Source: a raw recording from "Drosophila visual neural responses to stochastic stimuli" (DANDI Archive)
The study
The authors image neurons of the motion-detection circuit in the optic lobe of living Drosophila viewing visual stimuli. They alter ion channel expression in single cell types upstream of the direction-selective T4 (light edges) and T5 (dark edges) cells, to ask how input timing relates to speed tuning.

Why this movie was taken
It is one of many recordings comparing manipulated flies with controls, and was not chosen for what it shows. By its label this female is a genetic control: Tm3 driver, no manipulation. T4 and T5 express GCaMP6f (brighter when calcium rises), imaged by two-photon at 930 nm. Left: fluorescence, fixed contrast. Right: dF/F against each pixel's 25th percentile in the clip, -50% (black) to +489% (white), dim pixels damped. The clip covers 0-59.69 s, the first 780 of 12762 raw frames, 4 averaged per frame (195 frames, about 0.31 s each, assuming 13 Hz; the series header says 3 Hz). Smoothed by 1 px, enlarged 2x, scale unknown, possibly rotated or mirrored. Stored frames appear already motion-corrected, so black margins or jumps may occur; bleaching is uncorrected. Stripes or uniform flicker are probably stray stimulus light. Stimulus type and times are not stored.

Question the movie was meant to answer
Does calcium in T4 and T5 change during the visual session in this control fly, and if so where and when?

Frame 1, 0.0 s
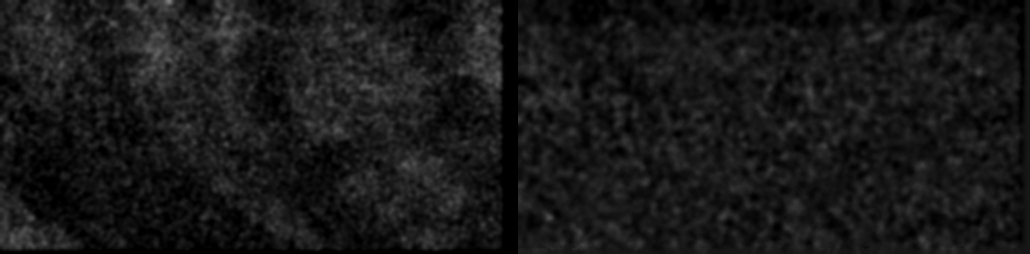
T4 and T5 cells are where the fly's visual system first computes the direction of motion, and at the start of this clip their calcium is close to rest. Work in other flies shows that T4 dendrites in the medulla collect light-edge signals from cells including Tm3 and Mi1, while T5 dendrites in the lobula collect dark-edge signals from Tm cells and CT1. Each cell compares inputs arriving from neighbouring points with different delays, and motion in its preferred direction depolarises it and opens calcium channels. Its axon ends in one of four lobula plate layers, sorted by preferred direction. Changing channels in an input such as Tm3 could shift those delays and so the speed tuning; this fly carries the driver alone, so its circuit should work normally.

GCaMP6f is dim, outlining broad, patchy bands of neuropil separated by darker gaps. These are probably T4/T5 axon terminals, perhaps with some dendrites, but the layers cannot be assigned from this view. The dF/F map is nearly uniform, with only fine grain like photon noise and no terminal or layer standing out, in the close-up either. Either no effective motion is reaching these cells or their responses are too weak to detect here.

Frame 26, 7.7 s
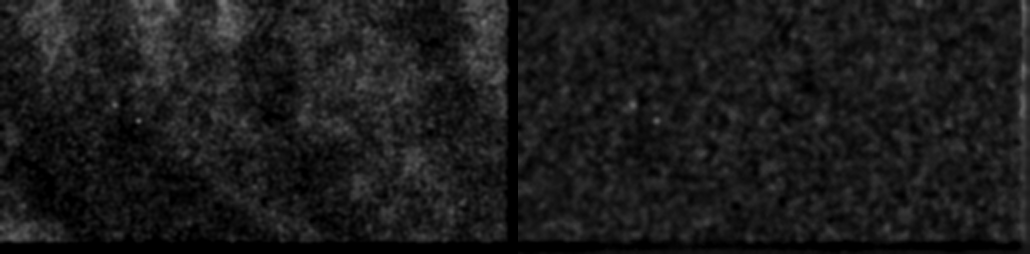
T4 and T5 stay near resting calcium through these eight seconds: no neuropil band brightens and holds, and the dF/F map keeps its even grain. That fits cells that are nearly silent without motion in their preferred direction; in other work they respond only weakly to static scenes or to slow overall changes in brightness. The stimulus is not recorded, so a still or blank screen, motion that misses these cells' receptive fields, and responses below this noise level all remain possible.

The strip that brightens at the tissue's edge from about 3.7 s is probably not calcium, because it follows the frame border, where motion correction leaves pixels with a poor baseline. Two small specks at 7.7 s are absent from the earlier views and are no more than isolated pixels, so they are more likely noise than active terminals. The same patches of GCaMP6f-filled neuropil remain recognisable, so loss of the imaging plane is an unlikely reason for the quiet.

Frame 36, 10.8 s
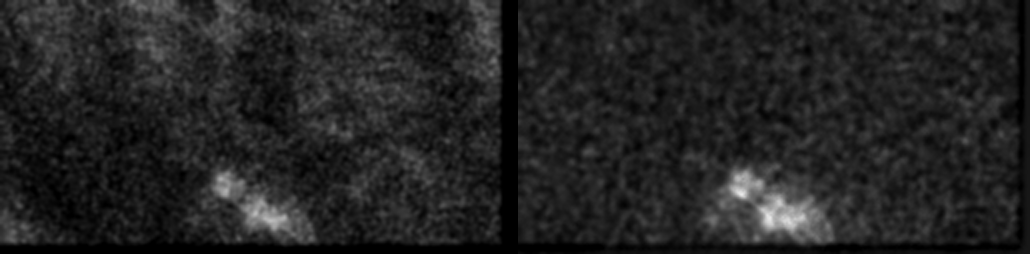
A small group of T4 and/or T5 neurites has just become active, beginning at the border of the imaged tissue. GCaMP6f was still at its resting level at 10.2 s; by 10.5 s a spot at the border had begun to brighten, and by 10.8 s two adjoining clumps further in have risen several-fold. A rise within about 0.6 s is expected when depolarisation opens calcium channels and GCaMP6f binds the calcium that enters. Tissue movement is an unlikely cause, since the other labelled patches stay in place and unchanged.

A diffuse glow has also climbed since about 7.7 s, by some 15-20% and over dim and labelled tissue alike. This is probably stray light from a brightening display rather than calcium, and it cannot make the local clumps. A light edge entering view, which would drive T4, is a reasonable guess, but the stimulus is not recorded.

T4/T5 arbors map visual space, so neighbouring clumps probably serve neighbouring points. The inward spread already suggests something moving across that map. The oblique band may be part of one lobula plate layer, but dendrites are also possible, and T4 cannot be separated from T5 here.

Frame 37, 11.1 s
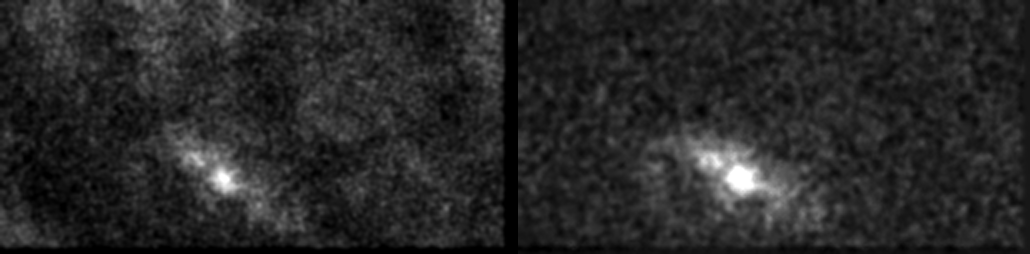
Activity is now travelling along the band of T4/T5 neurites, with neighbouring groups taking turns. In about 0.3 s the clump nearest the imaged border, strongly active at 10.8 s, falls to a faint trail. The clump next to it rises to the top of the dF/F scale, and a third, deeper along the same oblique line, begins to brighten. The whole arbor has not slid, because the other labelled patches keep their places while the active site shifts by about one clump.

This order supports the retinotopic reading: an object or edge is probably crossing the visual field and exciting successive columns of cells that share a preferred direction. The quick drop behind the front fits brief calcium entry, with pumps and buffers clearing it and GCaMP6f releasing it within a few hundred milliseconds. Calcium spreading along one neurite is less likely, since separate clumps peak in turn. The surrounding neuropil stays quiet, so the drive remains local.

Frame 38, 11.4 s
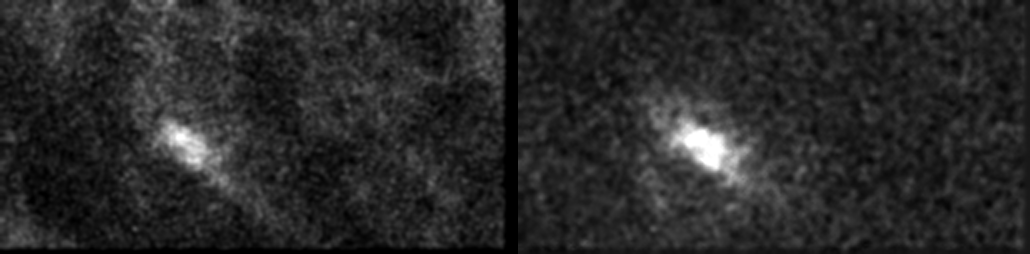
The wave of T4/T5 activity has moved on by about one more clump, still heading deeper along the oblique band. The third clump, only beginning to respond at 11.1 s, now reaches the top of the dF/F scale together with neurites just beyond it. The clump that peaked then has dropped to a weak trail in about 0.3 s, so each group stays strongly active only briefly.

Three successive peaks in one direction strengthen the idea of a stimulus sweeping across neighbouring columns. Probably, as it reaches each point, delayed and direct inputs coincide on the next cells' dendrites, while calcium clears from those it has left. The active patch is now longer and less compact, perhaps because adjoining columns overlap in the frame average; clipping prevents comparing their peaks. Faint signal ahead of the patch may be the next cells starting to respond. One pass in one direction cannot show that these cells are direction-selective. The rest of the neuropil remains quiet.

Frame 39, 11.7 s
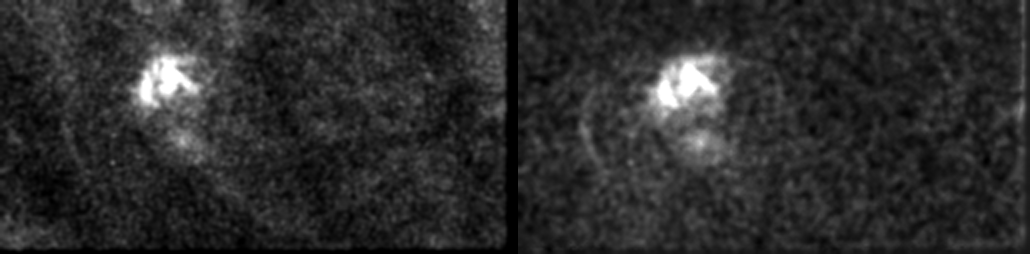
The wave of T4/T5 activity has reached a new group of neurites, and its path now bends away from the straight oblique line. Within about 0.3 s this group, faint at 11.4 s, rises to the top of the dF/F scale and becomes the brightest structure in the raw fluorescence, while the clump that peaked then falls to a weak glow. The faint signal ahead of the earlier patch was therefore probably these cells starting to respond.

The active group splits into separate lobes with dim gaps, suggesting several branches or terminals. Its strength could reflect more cells recruited, better-matched motion or denser GCaMP6f. The bend may follow a curved retinotopic map, although activity entering a neighbouring layer is also possible.

A thin curved process some distance to one side has also brightened faintly in both views. It may be an axon or connecting neurite of an active cell, but its connection cannot be traced. Most other neuropil stays quiet.

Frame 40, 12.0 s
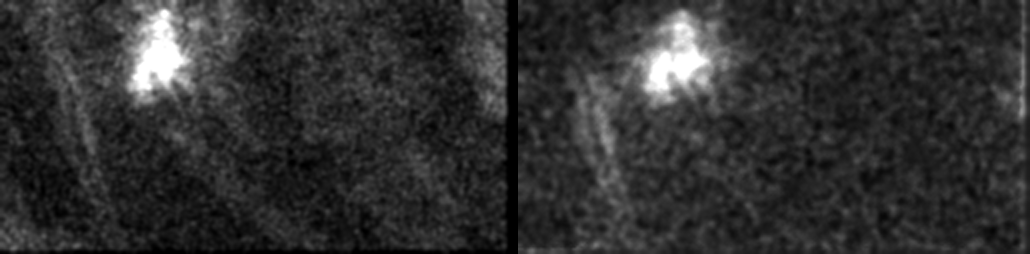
T4/T5 activity has moved farther along the bent path, and cells that responded at 11.7 s overlap with newly active ones. Calcium has risen in a new lobe ahead of the strongest patch, while the clump behind it, still glowing at 11.7 s, is back near baseline. This handover fits a stimulus reaching the next retinotopic positions as calcium clears from the last. The bright two-lobed group persists in similar form but slightly displaced, so a small tissue movement may exaggerate the advance; it would not by itself explain the new lobe.

The thin process beside the group has become clearer and longer, and now resolves into at least two nearly parallel strands. These are probably T4/T5 axons or connecting neurites carrying calcium signals from active cells, which supports the earlier suggestion. A slight focal shift could also have brought them into view, and no link to the active terminals can be traced. Most of the remaining neuropil stays quiet, so the drive is still local.

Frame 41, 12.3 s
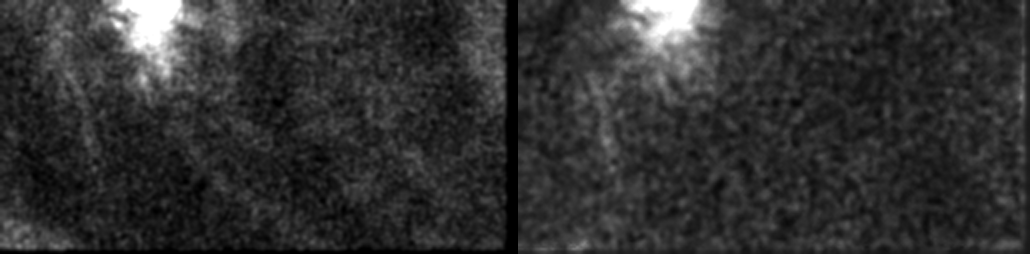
T4/T5 activity has passed to the next neurites along the bent path and now reaches the limit of the imaged field, so some active cells probably lie out of view. The lobe just recruited at 12.0 s and its neighbours have become the brightest site, at the top of the dF/F scale, while most of the two-lobed group behind them has fallen to a graded glow. That trail fits calcium being cleared and GCaMP6f releasing it, oldest responders first, as a stimulus moves on across the retinotopic map. Tissue movement may add to the apparent advance, but the thin strands stay nearly in place, so it is unlikely to explain all of it.

Those strands have faded as the two-lobed group declined. The shared timing weakly supports their being axons or neurites of those cells, although a focus change could also dim them. A small brightening at the opposite border is probably an edge artefact. Elsewhere the neuropil stays quiet.

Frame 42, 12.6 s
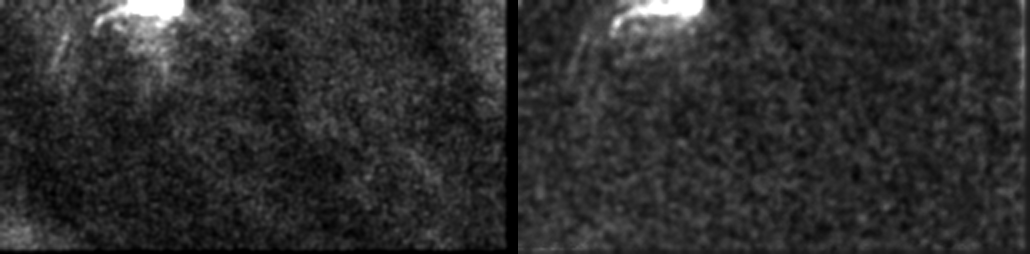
The wave of T4/T5 activity is leaving the imaged field. The cells still at the top of the dF/F scale now form a shallow strip along the field's limit, while the neurites just behind them, saturated at 12.3 s, have dropped to a faint glow within about 0.3 s. This is the same quick handover seen at each earlier step: probably the stimulus has moved on across the retinotopic map, and calcium is being cleared from the cells it has passed.

A thin, bright process now curves out from the side of the active group and appears continuous with it. This is the best sign so far that calcium also rises in the axons or connecting neurites of responding cells, although overlap in depth could mimic a join. Farther to the side, short strands have brightened nearer the border while the earlier strands have faded. They may belong to the newly recruited cells, each neurite lighting up with its own group, but a small focal shift could contribute. The remaining neuropil is quiet.

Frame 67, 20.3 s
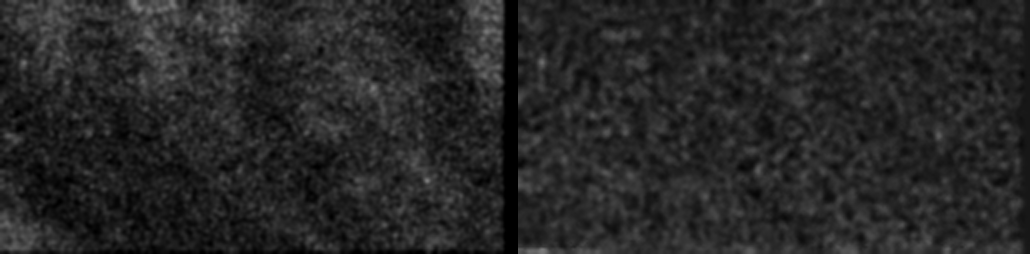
T4 and T5 have returned to rest after the wave. Calcium in the last active group, still at the top of the dF/F scale at 12.6 s, is back near baseline by 13.8 s, and no group of neurites responds again through 20.3 s. Once the drive stops, calcium channels close, pumps and exchangers remove the calcium, and GCaMP6f releases what it bound. The drop within 1.2 s fits that clearance and shows no lasting afteractivity.

The diffuse glow that began before the wave does not fall with it: it holds at about 35% through this interval. It adds nearly the same absolute amount to dim and brightly labelled tissue, whereas calcium would add more where there is more GCaMP6f, so it is probably light from a display that has stayed bright. If so, these cells are silent under steady light and signal the change only while it crosses their receptive fields, as expected of motion detectors.

The curved process and side strands lost their dF/F signal with the active group, while the resting neuropil patches stayed recognisable. This favours calcium in neurites of responding cells over a focus shift, though it does not trace their connections.

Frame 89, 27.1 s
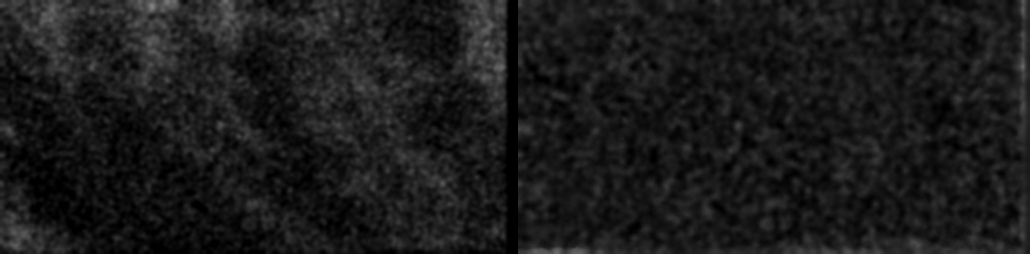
A second, weaker wave of T4/T5 activity runs along the same path as the first and in the same direction, and a separate group then responds well across the field. Calcium starts to rise near the border where the first wave entered at 22.8 s. At 23.1 s a compact clump just inside has gained nearly 300% dF/F, and by 24.3 s activity has passed along the oblique band and round the bend towards the first wave's exit, at no more than about half that strength. The same cells responding in the same order point to another stimulus sweeping across the same retinotopic columns in the same direction.

The diffuse display light falls in this interval, from about 30% dF/F at 20.9 s to near zero by 27.1 s, with a brief pause around the wave. A darkening edge that drives T5 more than T4 would therefore be a reasonable guess, and could explain the weaker calcium here, but the two cell types are not separable.

The distant group brightens gradually from about 24 s, forms a clump with a brighter core at 25.8 s and is near baseline at 27.1 s. Its slower course and separate site suggest later columns, another layer or other T4/T5 neurites. Brightening along the border is probably an edge artefact.

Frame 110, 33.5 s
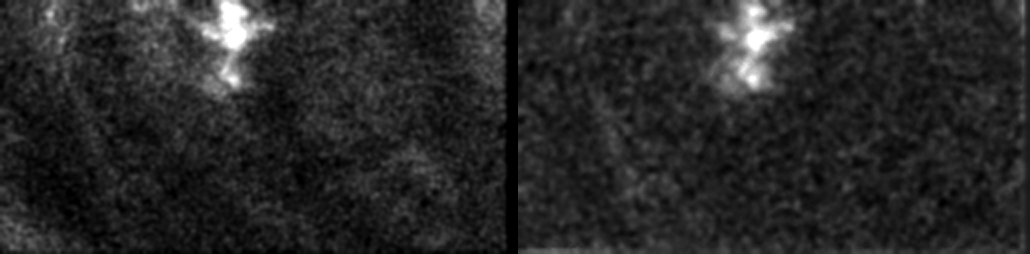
T4/T5 cells begin another strong response after about six seconds of rest, and it uses a different set of neurites from the two earlier waves. Calcium stays near baseline from 27.1 to 32.3 s. At 32.6 s one neuropil patch at the imaged border glows faintly, brightest at 32.9 s. At 33.2 s a group some distance along that border is strongly active, and by 33.5 s it has reached the top of the dF/F scale and extended inward. The rise takes under a second, as expected from calcium entry through channels opened by depolarisation. The other resting patches keep their places, so tissue movement is unlikely.

Activity enters at the border where the earlier waves left, but beside their band, whose own cells are almost silent. The diffuse display light is climbing again, as it did before the first wave, so another light edge is a reasonable guess.

The active group has two lobes joined by a narrow bridge, with short side branches, suggesting arbors of a few neighbouring cells; others may respond out of view. A thin oblique strand below the first patch has also brightened modestly, well apart from the group. It is probably an axon or connecting neurite, though no link is visible.

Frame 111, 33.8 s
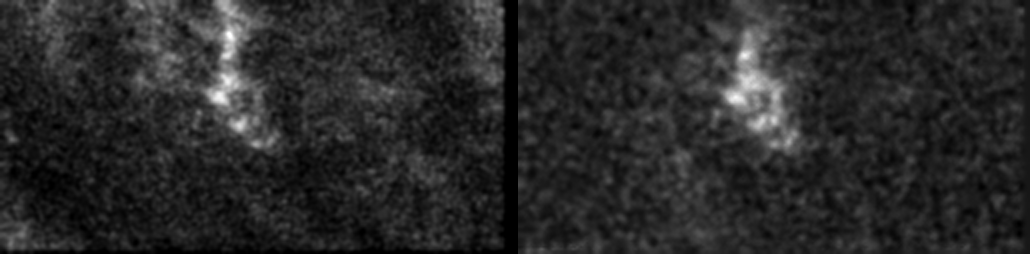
Activity in T4/T5 keeps moving inward from the imaged border, handed from one group of neurites to the next. In about 0.3 s the lobe nearest the border falls from the top of the dF/F scale to a narrow, weaker strand. The second lobe stays strongly active, and neurites just beyond it, at baseline at 33.5 s, gain about 150%. A stimulus is probably reaching adjoining retinotopic positions as calcium clears from the cells it has left. The direction is opposite to that of the two earlier waves, which ran toward this border, and the path lies beside theirs. Cells that prefer the opposite direction, ending in a neighbouring layer, could produce this.

The new group is a loose chain of small bright swellings around dimmer gaps, as expected of branched terminals or dendrites with varicosities. It is weaker than its predecessor, perhaps because calcium is still rising or fewer cells are driven. Slight tissue movement may add to the advance but would not create this new pattern. The distant oblique strand has faded, so its signal was also brief.

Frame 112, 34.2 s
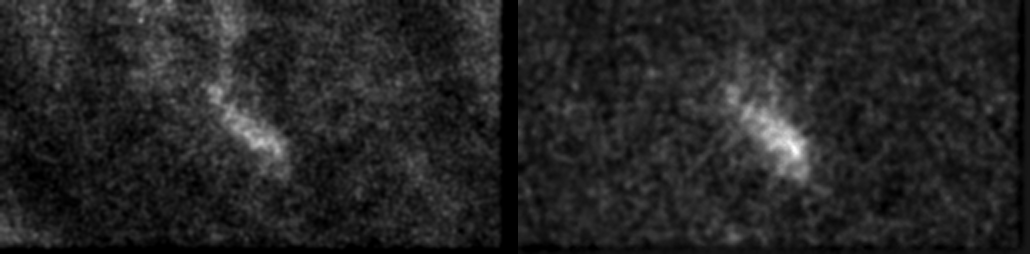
This inward wave of T4/T5 activity has taken another step, and the cells just starting to respond at 33.8 s now lead it. Their loose chain of swellings has filled into a continuous oblique band, with dF/F highest toward its inner end. This supports the earlier suggestion that their calcium was still rising. Over the same 0.3 s the strand near the imaged border returns almost to baseline and the second lobe drops to a weak glow, as expected when channels close and calcium is cleared.

The trailing side retreats farther than the leading tip advances, so fewer neurites are active together; perhaps the stimulus is driving a narrower set of columns. The border strand is still dimly visible in raw fluorescence at its resting level, so it has lost calcium signal rather than left the focal plane. A small tissue shift could not produce this reversal in which end is brighter. The surrounding neuropil stays quiet, consistent with local, retinotopic drive.

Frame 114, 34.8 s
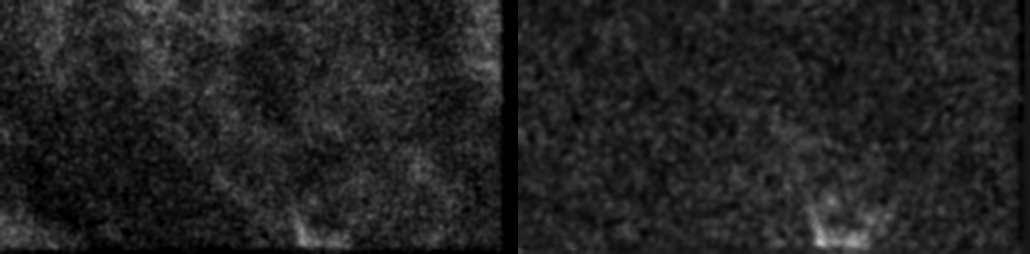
The wave of T4/T5 activity has crossed to the opposite limit of the imaged field, again by handover between neurites. The oblique band that led at 34.2 s falls to about half by 34.5 s and is almost at baseline by 34.8 s, while faint spots appear ahead of it and a new response follows farther along. Calcium is probably cleared from cells the stimulus has left as it drives the next retinotopic columns.

This wave has now run the reverse way to the two before it, along an adjoining band, and the cells of their band have barely responded. In other flies T4 and T5 cells with opposite preferred directions end in neighbouring lobula plate layers [PMC5582866]. The simplest reading is that opposite motion has driven a second direction-selective population, although the layers cannot be named here.

The new group forms two diverging arms around a dim centre, as expected of branches or terminals of neighbouring arbors, and more active cells may lie out of view. Brightening along the border can come from motion correction, but here raw fluorescence rises too and the arms extend inward, so calcium is likelier. The tissue shifted slightly at 34.5 s and may have changed focus.

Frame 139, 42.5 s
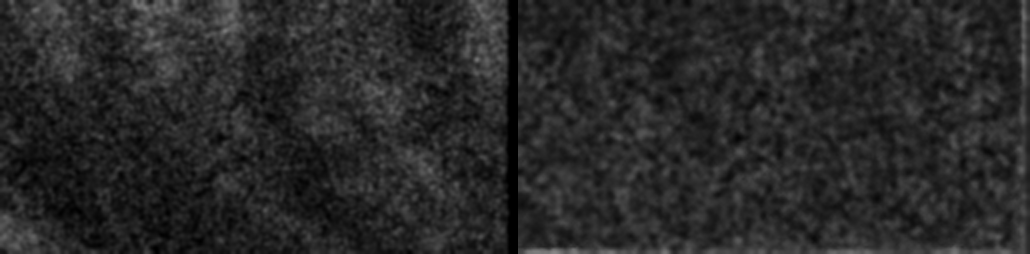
T4 and T5 have gone back to rest after this wave, much as they did after the first. Calcium in the two-armed group that was active at 34.8 s is near baseline by 35.4 s, and no group of neurites responds again through 42.5 s. Loss in well under a second fits calcium channels closing as the drive ends, while pumps and exchangers clear calcium and GCaMP6f releases it. Three waves have now ended without visible afteractivity, so these cells probably signal motion only while it is effective for them.

The diffuse display light, after a small dip around the end of the wave, climbs to about 35% by 39 s and then holds. The cells stay silent through both the climb and the steady bright period, so brightening alone does not drive them visibly; probably the edge has left the columns imaged here.

The resting neuropil patches stay recognisable, so loss of the focal plane is unlikely to explain the quiet. A thin dF/F strip persists along the imaged border without arms or matching raw fluorescence, so it is probably a motion-correction artefact; this contrast strengthens the reading of the earlier arms as calcium.

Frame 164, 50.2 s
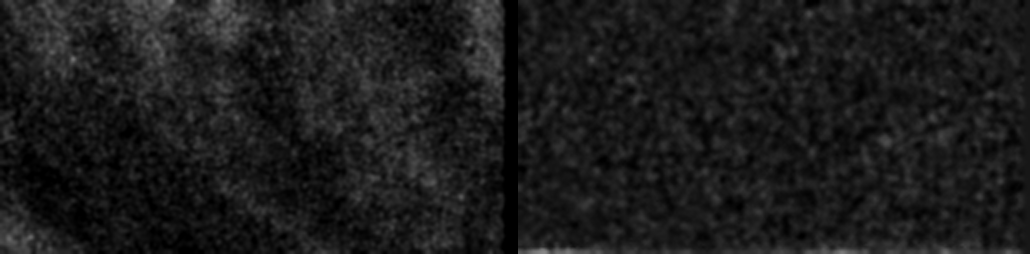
A weak wave of T4/T5 activity crosses the imaged neuropil along the path of the previous wave and in the same direction, then dies out. Calcium rises near the imaged border at 45.5 s. By 45.8 s the next neurites inward are active, at 46.2 s a short oblique chain of small clumps, and at 46.5 s the group beyond it, which is the strongest at nearly 200% dF/F; by 47.1 s all are near baseline. The separate swellings suggest varicosities or terminals of neighbouring cells. A stepwise handover fits calcium entry and clearance in successive retinotopic columns better than tissue movement, because the other resting patches stay in place.

The diffuse display light falls from about 44 s to near its lowest level by 50.2 s, as it did around the weak wave near 23 s. A dark edge moving in the same direction as the preceding stimulus, and driving T5, would fit both the path and the weaker calcium, but this is a guess. Bleaching is an unlikely cause of the dimming, since the glow has already fallen and recovered once.

The broad patch well across the field brightens faintly from 48.6 to 49.8 s, late in the darkening, as it did at 25-26 s. The tissue shifts at the same time, so this response is uncertain.

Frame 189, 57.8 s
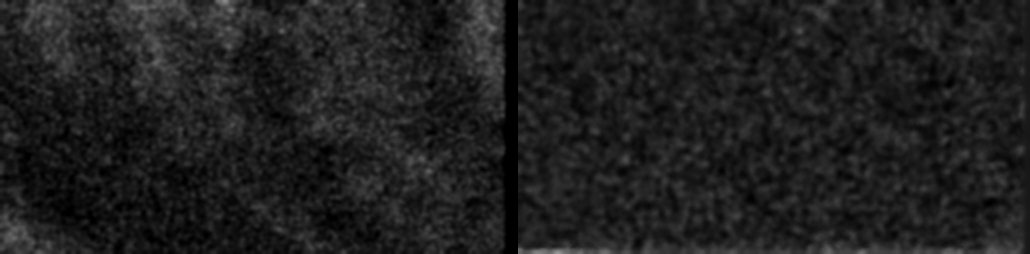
T4 and T5 stay near resting calcium through these eight seconds. No group of neurites brightens in dF/F in any of the frames about 0.3 s apart, so neither a strong wave nor a weak one like those near 23 and 46 s has passed through this plane. The faint thin line at 50.2 s is gone by 51.4 s, so it was probably noise.

The diffuse display light stays at its lowest from about 51 to 55.5 s and then begins to climb, reaching about 10% dF/F by 57.8 s. The cells are therefore quiet under a steady dim display, as they were under a steady bright one, which fits neurons that need motion rather than a given light level. The climb resembles those that preceded both strong waves, so the display is probably brightening again, perhaps with motion that has not yet reached these receptive fields.

A neuropil patch and thin strand become clearer in raw fluorescence at times, without a matching dF/F rise, which suggests resting GCaMP6f rather than calcium entry. The tissue shifts briefly around 54.2 s, yet the same patches remain recognisable, so lost focus is unlikely to explain the quiet.

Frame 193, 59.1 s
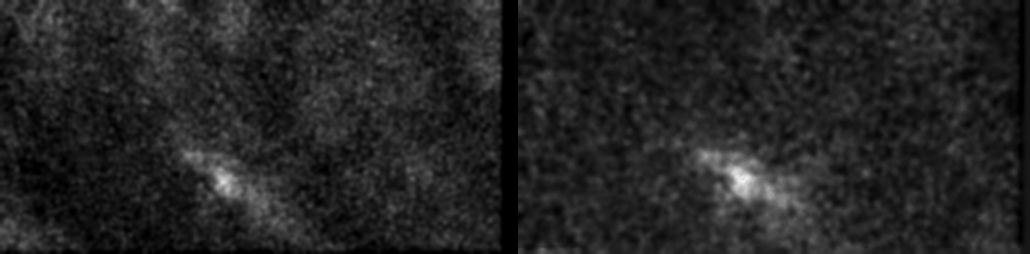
A group of T4/T5 neurites begins a third strong response, the fifth wave in all. Calcium is still at rest at 58.5 s, but by 58.8 s an oblique band running in from the imaged border has risen to a middling dF/F, strongest toward that border. About 0.3 s later the peak lies further in: a compact core nears the top of the dF/F scale, a thinner branch lights up ahead of it, and the border end fades to a weak trail. This fits the handover seen in the earlier waves, probably a stimulus reaching the next retinotopic columns as calcium is cleared behind it. A small tissue shift accompanies the onset, but would not make the core several-fold brighter while the other patches hold steady.

The wave enters where the first one did and moves through the same neurites in the same direction and order, 48 s later, though its peaks are about a quarter dimmer in raw fluorescence. The diffuse display light is again rising. Both points suggest that the stimulus which drove the first wave, probably a light edge moving the same way, has come round again.

